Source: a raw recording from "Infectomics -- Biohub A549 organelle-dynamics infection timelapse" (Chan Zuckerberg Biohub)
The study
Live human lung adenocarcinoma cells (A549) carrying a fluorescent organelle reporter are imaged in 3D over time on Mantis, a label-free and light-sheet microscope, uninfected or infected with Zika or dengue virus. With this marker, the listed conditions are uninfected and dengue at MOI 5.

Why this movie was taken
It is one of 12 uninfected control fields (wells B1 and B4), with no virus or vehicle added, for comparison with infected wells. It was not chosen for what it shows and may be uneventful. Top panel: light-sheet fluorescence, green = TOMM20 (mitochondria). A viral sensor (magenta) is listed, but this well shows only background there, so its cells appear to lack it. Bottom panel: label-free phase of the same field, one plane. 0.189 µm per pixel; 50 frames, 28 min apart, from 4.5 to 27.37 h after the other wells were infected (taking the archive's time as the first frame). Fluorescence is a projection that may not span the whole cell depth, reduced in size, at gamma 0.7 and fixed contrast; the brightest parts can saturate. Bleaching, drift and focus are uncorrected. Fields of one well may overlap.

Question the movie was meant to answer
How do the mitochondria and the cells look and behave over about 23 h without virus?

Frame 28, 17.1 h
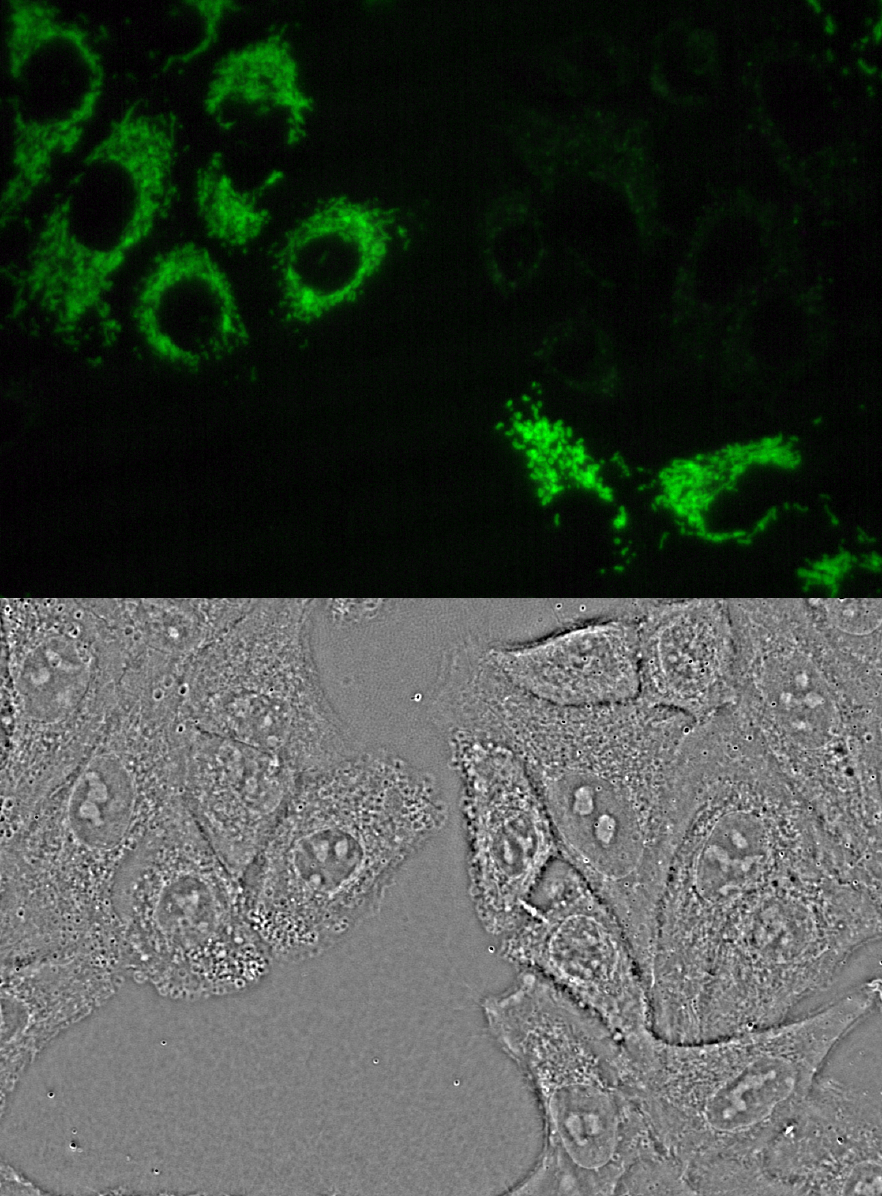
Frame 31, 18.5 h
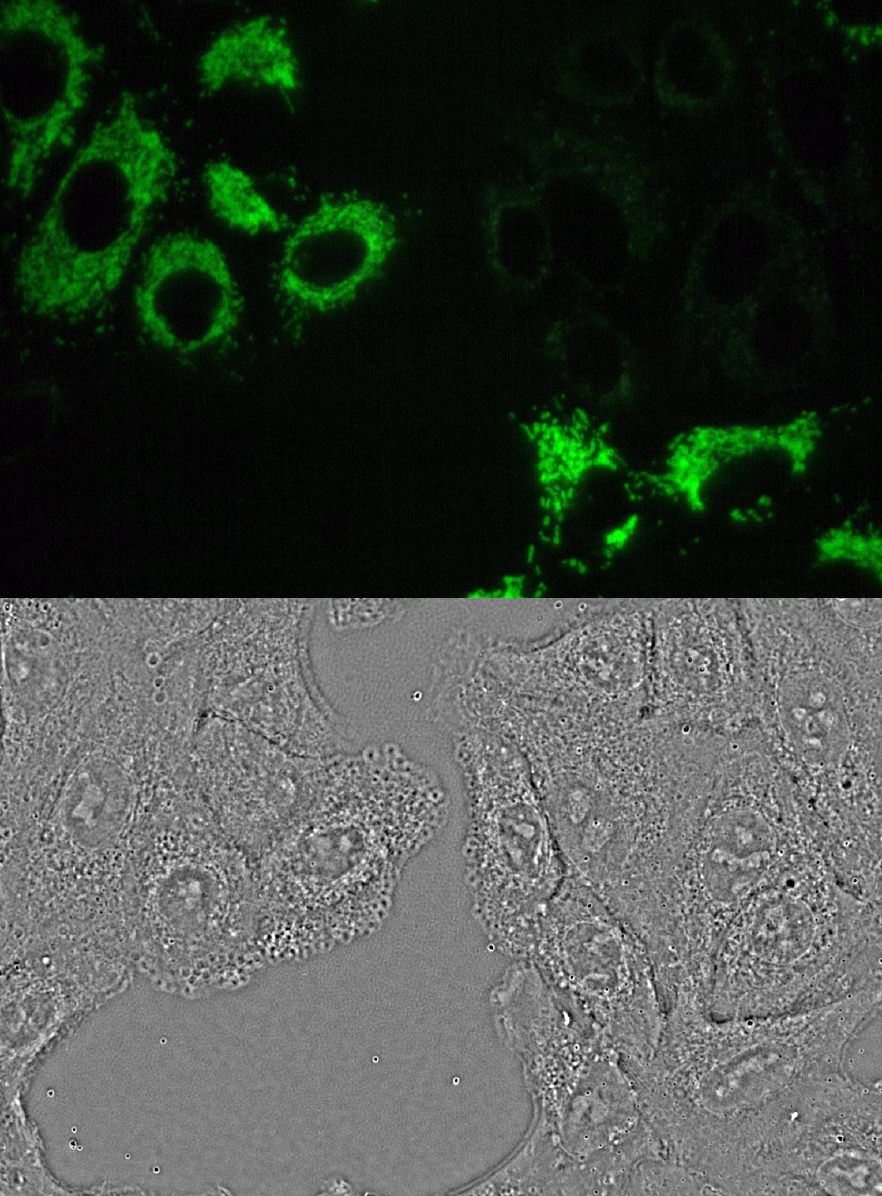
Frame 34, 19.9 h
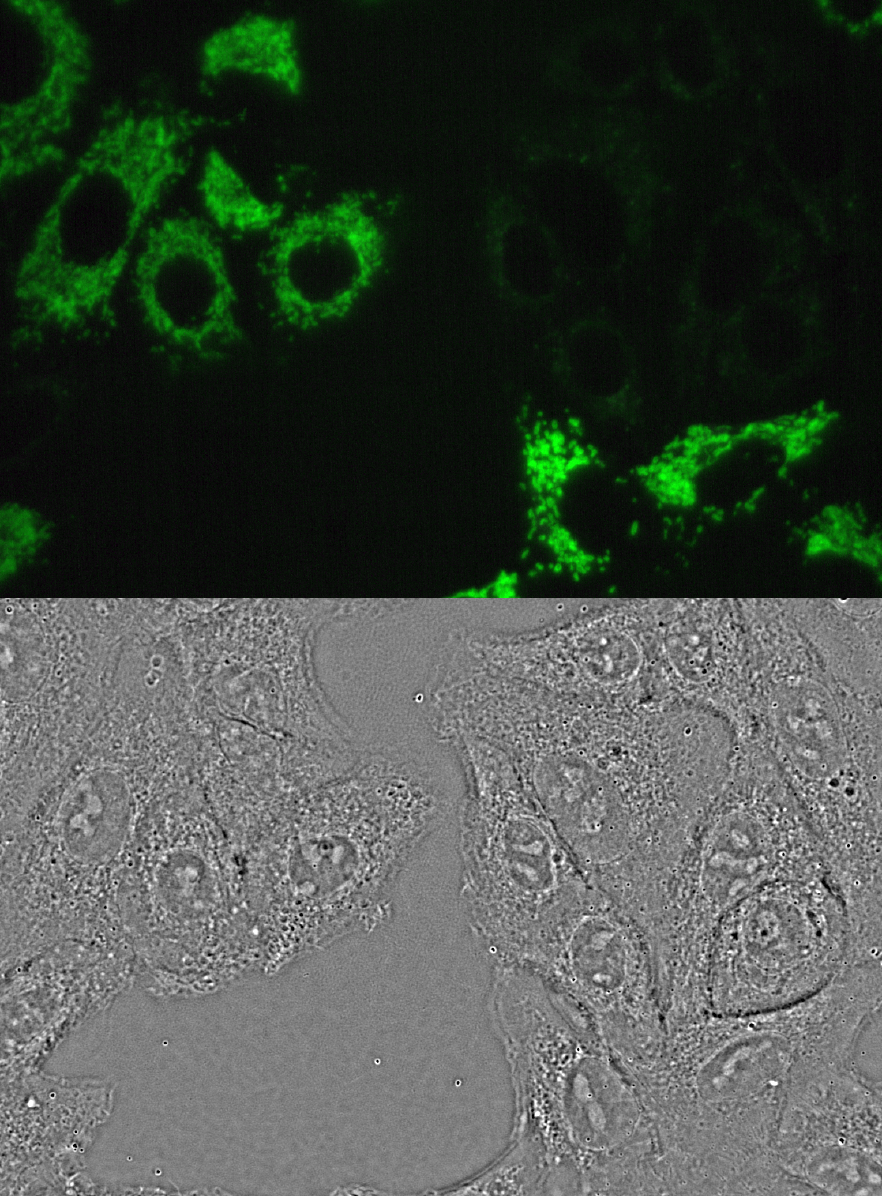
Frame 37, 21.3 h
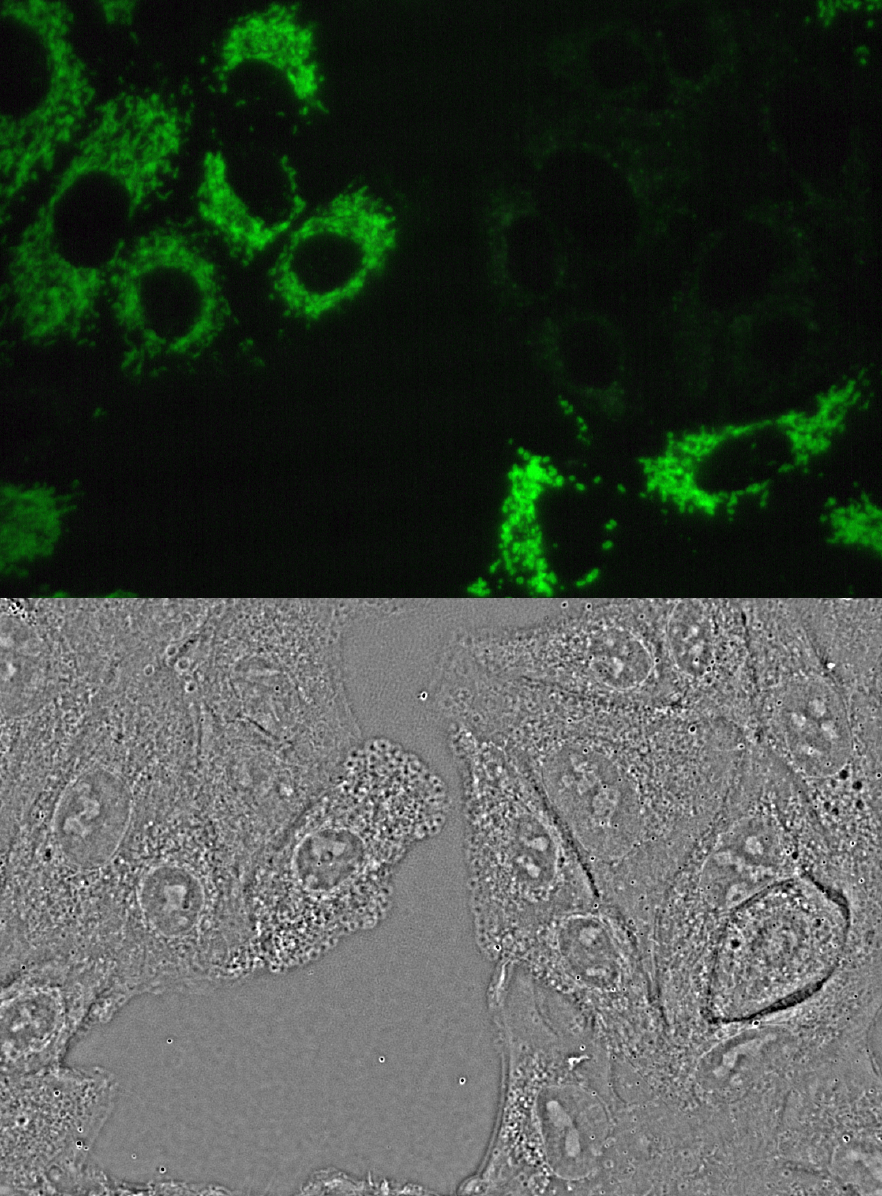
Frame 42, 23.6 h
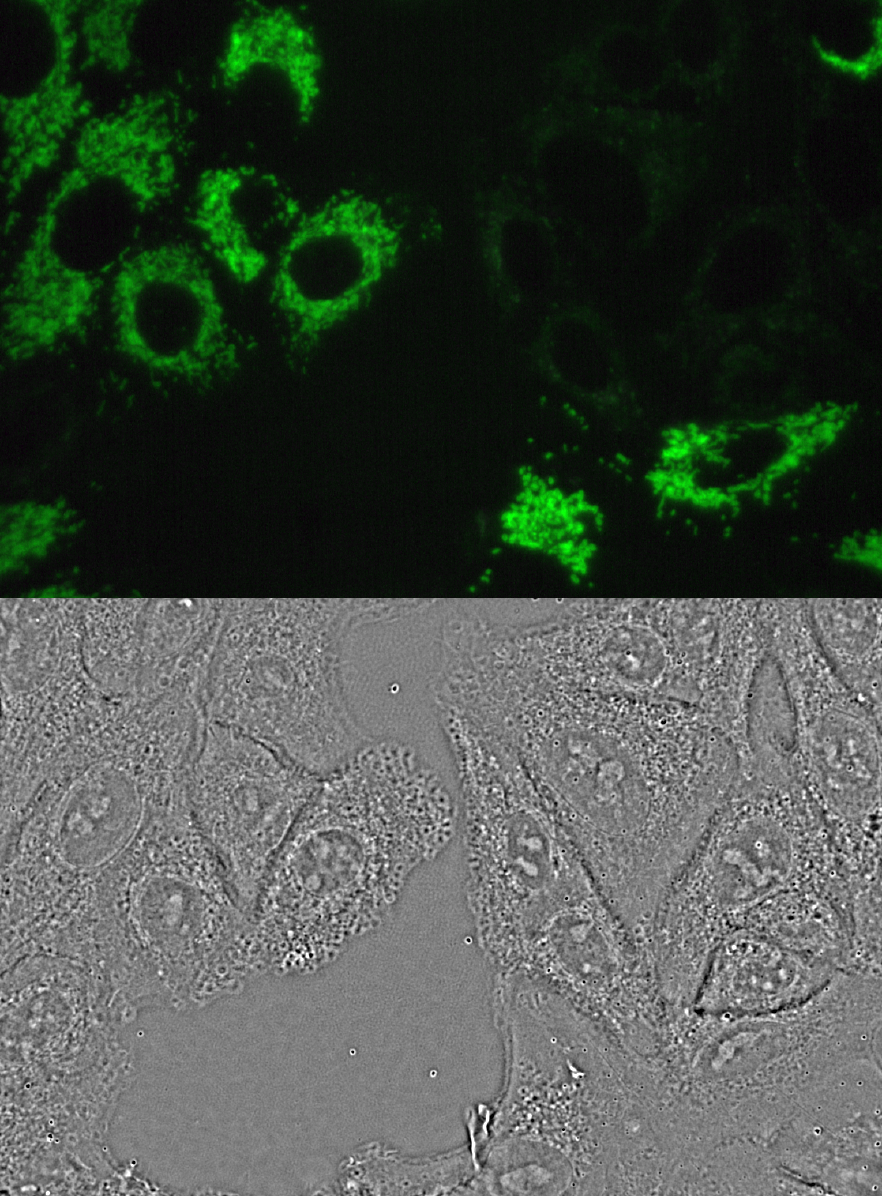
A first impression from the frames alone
One cell repeatedly contracts and respreads about every two hours without dividing. Seen: the cell is thick, coarsely granular and scalloped around 16.6, 18.5-19.0, 21.3-21.8, 23.2-24.1, 25.5-26.0 and 27.4 h, and flat and ruffled in between, with its nucleus intact. Its neighbours in the same focal plane do not follow the rhythm. Known: actomyosin excitability usually cycles over seconds to minutes. Inference: a cycle of about two hours needs a slower step, such as adhesion turnover, transcriptional or ERK/YAP feedback, volume regulation, or repeated collisions with the facing island. The 28 min sampling and only six episodes leave the regularity uncertain.

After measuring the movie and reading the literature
A cell at a gap alternates between two states
One uninfected lung cancer cell at the edge of a gap switched about six times in 11 hours between a flat, ruffled look and a granule-filled look, its free edge tending to lie further out, not in, when granular; pictures of one plane every 28 minutes cannot establish a true two-hour rhythm or its cause.

Three tests the claim needs could not be run: imaging faster than 28 min, measuring height in 3D, and outlining the whole cell, whose inner border is indistinct. The test of contraction at the free edge came out against it.

What is seen is one cell. After a division in the left-hand island, the outer daughter sits at the margin of an open gap. From 16.6 h it alternates between a flat look, with a ruffling fringe beyond its granules, and a look in which coarse granules reach a scalloped margin. All six episodes listed by the first reader appear as texture peaks. The nucleus remains intact, so these are not failed mitoses.

The change is not a stage or global focus shift: debris sharpness does not follow it, and none of seven neighbour regions with visible results has a significant rhythm. It persists when measured in a sector following the nucleus. However, the movie shows one phase plane taken from a volume. Granules rising or falling through that plane could cause part of the change, and debris cannot exclude this. The fluorescence projection plays no part in the claim.

Contraction is not supported. Edge area tends to rise with granularity (change r = +0.57), and the nucleus tends to move toward the gap. Four of four interior peaks exceed the average of their flanking troughs. This is only a tendency: granular frames 27, 31 and 46 are each smaller than a nearby flat frame, and the lobe correlation is just +0.38 at the lowest threshold. I infer, without having shown it, that granule-rich cytoplasm shifts outward.

The rhythm is weak. A period of 2.2-2.3 h gives shuffle p of 0.013-0.028, or 0.065 over the longer window, for a cell chosen because it looked rhythmic. Other tiles in its own movie are more regular, and three in another movie have higher scores at longer periods. A cycle of about 23 or 35 min could be aliased to this period, although some granular phases last two or three frames. Whether a slow biochemical step is needed cannot be told.

No convincing second case appeared in four other control movies, but cells were not tracked there and the highest-scoring tiles in one were not viewed closely.

The archive has no paper. The nearest work opened, PMC5436877, treats random and oscillatory lamellipodia in melanoma cells. What remains new is only the granule-filled alternation in a single A549 cell: real, of a known kind, with unproven period and cause.

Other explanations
1. Granules moving vertically through the single displayed phase plane, with little lateral change: about 12%. For: one plane was excerpted from a 3D volume, and debris tests only global focus. Against: margin and nuclear position change too. Not testable here.
2. A true cycle of about 2.2 h needing a slow step: about 10%. For: both halves peak at 4.5-5.4 frames; positive autocorrelation at lags 4-5. Against: six peaks, one cell chosen after looking, p = 0.065 over the longer window.
3. A faster cycle aliased by 28 min sampling (about 23 or 35 min would appear as about 2.2 h): about 8%. Against: some granular phases last 2-3 frames (37-38, 41-43, 46-47).
4. Contraction and respreading as stated: about 6%. For: scalloped margin, dark inner border, slight fall in nuclear area, three granular frames smaller than a nearby flat frame. Against: edge area correlates positively with granularity overall.
5. Pushing by the inner sister pair or contact with the facing island: about 3%. For: inner-neighbour texture anticorrelated, r = -0.51, possibly mask spill-over.
6. Focus, stage or display artefact: about 1%, from debris and neighbours.

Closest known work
Nearest opened: PMC5436877 (keyword passages), a model of observed melanoma cells on fibronectin-coated posts with persistent, random or oscillatory lamellipodia, explained by Rac/Rho plus matrix feedback. Same: repeated protrusion and retraction in single cells, including an irregular class. Differs: melanoma, patterned substrate, two opposed lamellipodia. Left as new: only the granule-filled versus fringed alternation in one A549 cell.
PMC4432390 (opened, keyword passages): EGF-triggered protrusion then myosin-dependent retraction in MCF10A within minutes. Same: epithelial edge cycle. Differs: induced, much faster.
PMC7380942 (abstract only): Rac1/Rho oscillations drive front protrusion and retraction. No granular alternation in the abstract.
PMC7309086 (abstract only): impedance fluctuations from cell micromotion; an electrode-scale signal, not a single-cell state switch.
PMC5902610 (abstract only): recurrent circular dorsal ruffles as an excitable system.

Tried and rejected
Global focus and stage shift as the cause: rejected by debris dots. Regular contraction: not supported at three segmentation thresholds, all with positive sign, though thin lamella may be missed in flat frames and three granular frames are smaller than a nearby flat one. Frame 50 segmentation in a check was wrong (hole filling) and was redone in a check. Ray-based edge radii: 9 of 9 usable angles positive with the lobe, but weak (0.19-0.50). Mitochondrial spread is dominated by a step near frame 41, and summed signal dips at 32 and 39; no clean readout. Automatic nuclear contours failed in frames 27 and 31-33, so area used 34-50 only, and nuclear centres were partly set by hand. Phase-correlation registration erred by up to 22 px per step on the main movie, so dots were used there; in other movies registration was unvalidated, and other2 jumped 28 px. Checks failed from coding errors. Dengue movies were not opened, as they do not test a claim about an uninfected cell. Corrected from my first draft: other5 does not exceed this cell's tile score, other4 does; and all seven visible neighbours, not six, lack a rhythm.

